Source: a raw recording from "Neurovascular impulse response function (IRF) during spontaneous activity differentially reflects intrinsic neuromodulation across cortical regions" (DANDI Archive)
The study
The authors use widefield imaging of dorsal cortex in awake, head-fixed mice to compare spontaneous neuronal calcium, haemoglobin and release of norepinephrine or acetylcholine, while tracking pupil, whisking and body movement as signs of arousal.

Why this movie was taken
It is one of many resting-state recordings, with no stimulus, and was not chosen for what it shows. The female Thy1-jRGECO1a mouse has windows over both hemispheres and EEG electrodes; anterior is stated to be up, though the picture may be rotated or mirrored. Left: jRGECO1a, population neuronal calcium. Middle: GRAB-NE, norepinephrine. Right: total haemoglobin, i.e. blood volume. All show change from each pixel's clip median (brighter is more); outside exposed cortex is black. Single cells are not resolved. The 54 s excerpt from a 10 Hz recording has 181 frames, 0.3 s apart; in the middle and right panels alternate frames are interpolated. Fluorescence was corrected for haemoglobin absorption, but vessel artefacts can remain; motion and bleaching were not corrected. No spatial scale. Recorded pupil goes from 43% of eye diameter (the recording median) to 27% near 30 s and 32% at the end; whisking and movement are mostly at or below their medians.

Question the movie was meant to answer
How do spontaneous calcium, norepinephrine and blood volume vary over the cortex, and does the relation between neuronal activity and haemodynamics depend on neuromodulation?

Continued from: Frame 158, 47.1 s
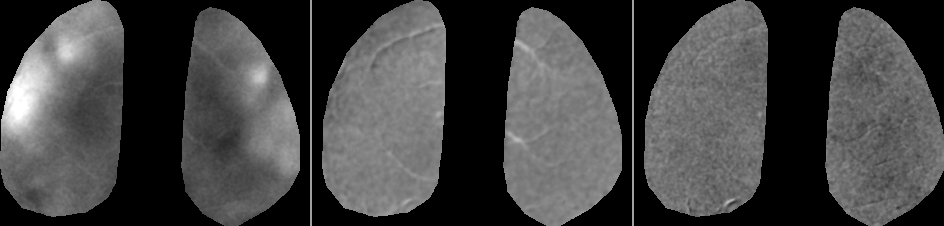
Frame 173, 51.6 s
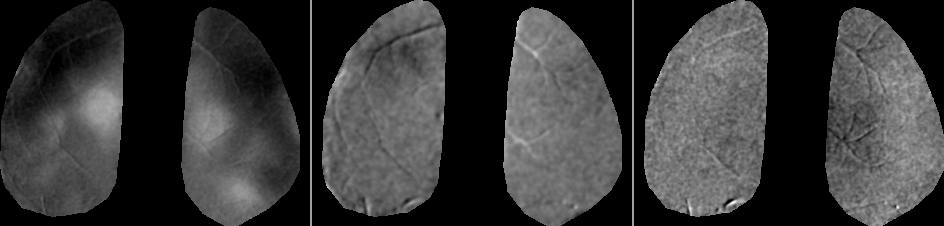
Pyramidal networks run two off-on cycles, probably slow waves. Cortex falls broadly silent at 48.0 s, lateral cortex flares again on both sides at 48.3–48.6 s, and a second silence at 49.2 s is deepest frontally on both sides. Frontal-to-middle cortex restarts in both hemispheres at 49.5 s and is then sustained mainly in one, with a weaker focus opposite at 50.1 s. Lateral cortex flares on both sides by 51.0 s, and activity occupies mirrored medial patches by 51.6 s as frontal cortex silences.

GRAB-NE is high from 47.4 to 49.2 s, peaking near 48.6 s, when the anterior rings reappear. One silence comes before that peak and one after, with a flare between, so the peak does not simply trigger silence; at most both reflect a shared arousal rhythm.

Blood volume is lowest at 48.6 s, so the lateral flares at 45.6 and 47.1 s bring no absolute rise. Noradrenergic constriction fits, but so do residual absorption and a widespread fall that hides local responses. It rises by 51.0 s, anteriorly in the hemisphere with stronger frontal activity 0.9 s earlier, while medial cortex opposite stays low. GRAB-NE darkens locally over that anterior rise, and its ring there dims while the opposite one does not, suggesting residual absorption rather than broadcast clearance.

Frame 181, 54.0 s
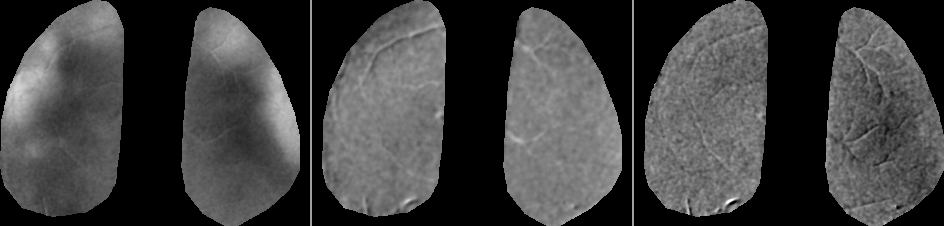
Pyramidal networks run more off-on cycles, probably slow waves, as the recording ends. The mirrored medial patches of 51.6 s give way by 51.9 s to scattered lateral and frontal foci, and at 52.2 s the whole lateral margin flares on both sides, most intensely in one hemisphere. Activity spreads to that side's lateral-to-middle cortex at 52.5 s, then collapses on both sides within 0.3 s. Small lateral foci reappear at 53.1 s; the same hemisphere's lateral cortex flares at 53.4 s and the opposite one at 53.7 s, leaving both lateral margins active at 54.0 s. Frontal cortex joins while the middle goes quiet.

Blood volume rises in mirrored medial patches at 52.8 s, about 1.2 s after the medial activity and by about half a micromolar, as neurovascular coupling predicts. It falls by 54.0 s, although the flares of 52.2–52.5 s should by then be driving dilation.

GRAB-NE dips slightly at 53.4 s and returns toward its median, with no ring reappearing. A large norepinephrine surge is therefore not needed for blood volume to fall; the calcium collapse may contribute. Paired vessel edges indicate motion, so arteriole calibre cannot be judged.

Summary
In this awake mouse, pyramidal populations form local, mirrored foci that flare and fall silent within a fraction of a second, and arterioles follow them locally. Matching areas in the two hemispheres rise and fall together (correlation about 0.7), while frontolateral and lateral cortex are active independently. Intense flares and silences occur throughout (flares at 3.0, 12.3, 13.8, 19.5, 33.3 and 45.6 s; silences at 6.9, 13.5, 25.8, 42.3 and 49.2 s), with only somewhat larger fluctuations after 18 s. As the pupil narrows this resembles drowsy slow waves, though sleep state was not shown. Blood volume rises where calcium rose about 1.2 s earlier (20.4, 22.8, 39.3, 52.8 s), as expected from arteriolar dilation. On top of this, blood volume and GRAB-NE swing in opposite directions over both hemispheres at zero lag (GRAB-NE high and blood volume low at 1.8, 16.8 and 42.0 s; reversed at 40.2 and 45.0 s). Noradrenergic constriction, a shared drive and residual haemoglobin absorption could each produce that mirror. GRAB-NE also drifts down over the first 30 s with the pupil, compatible with falling arousal.

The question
The movie answers the first part and leaves the second open. Calcium is local and mirrored (27.6, 45.0 s), and blood volume combines a local response delayed by about a second (correlation near 0.4 once the whole-cortex average is removed) with a widespread component. The absolute response to similar flares varies: strong at 20.4 and 39.3 s, none after 45.6 s. But after 45.6 s lateral cortex fell less than the rest of its hemisphere, so its response may be hidden under the widespread fall rather than lost. Whether that fall is noradrenergic is uncertain. Whole-field GRAB-NE and blood volume correlate at about −0.8 with no lag, whereas constriction should trail release. Where the hemispheres differ, the ring brightness follows local blood volume and trails local calcium, as absorption would and broadcast release would not. The opposition recurs in another recording of this mouse (−0.66) and in another mouse (−0.48), but is weak in a mouse with a sensor that cannot bind norepinephrine (−0.2), so absorption common to all animals is not the whole explanation. That mutant signal nevertheless tracked pupil, so tracking pupil does not prove norepinephrine. In other work widefield GRAB-NE responses resembled those of inert GFP [PMC12119086]. Acetylcholine was not measured here.

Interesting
1. GRAB-NE and blood volume are near mirror images, flipping within 0.6 s (15.6–16.2, 40.8–41.4, 44.4–45.0 s). This could be real norepinephrine acting with a common arousal drive, or residual absorption. Confidence is high for the mirror and low for its cause. The mutant sensor in matched mice at the same drowsy arousal level, or locus coeruleus silencing, would separate these.

2. Frontolateral and lateral foci are mirrored, suggesting callosal or shared thalamic coordination. Some episodes shift backward (32.4–33.3, 34.5–35.7 s), but over the whole clip frontolateral activity does not reliably lead lateral activity, and 45.0 s looked like restart at several sites. Confidence is high for symmetry and low for a regular travelling wave. Silences also fall at both high and low GRAB-NE (25.8 and 42.3 s against 34.2 and 45.3 s), so no link to norepinephrine peaks is shown. Faster imaging with callosal or thalamic silencing would help.

3. Blood volume fluctuates about 1.6 times more in one hemisphere, even after similar flares (22.8 s). Arterial layout or vascular reactivity might differ, but so might window optics. Confidence is high for the asymmetry and low for its cause. Matched bilateral stimulation with two-photon arteriole diameter measurements would test this.

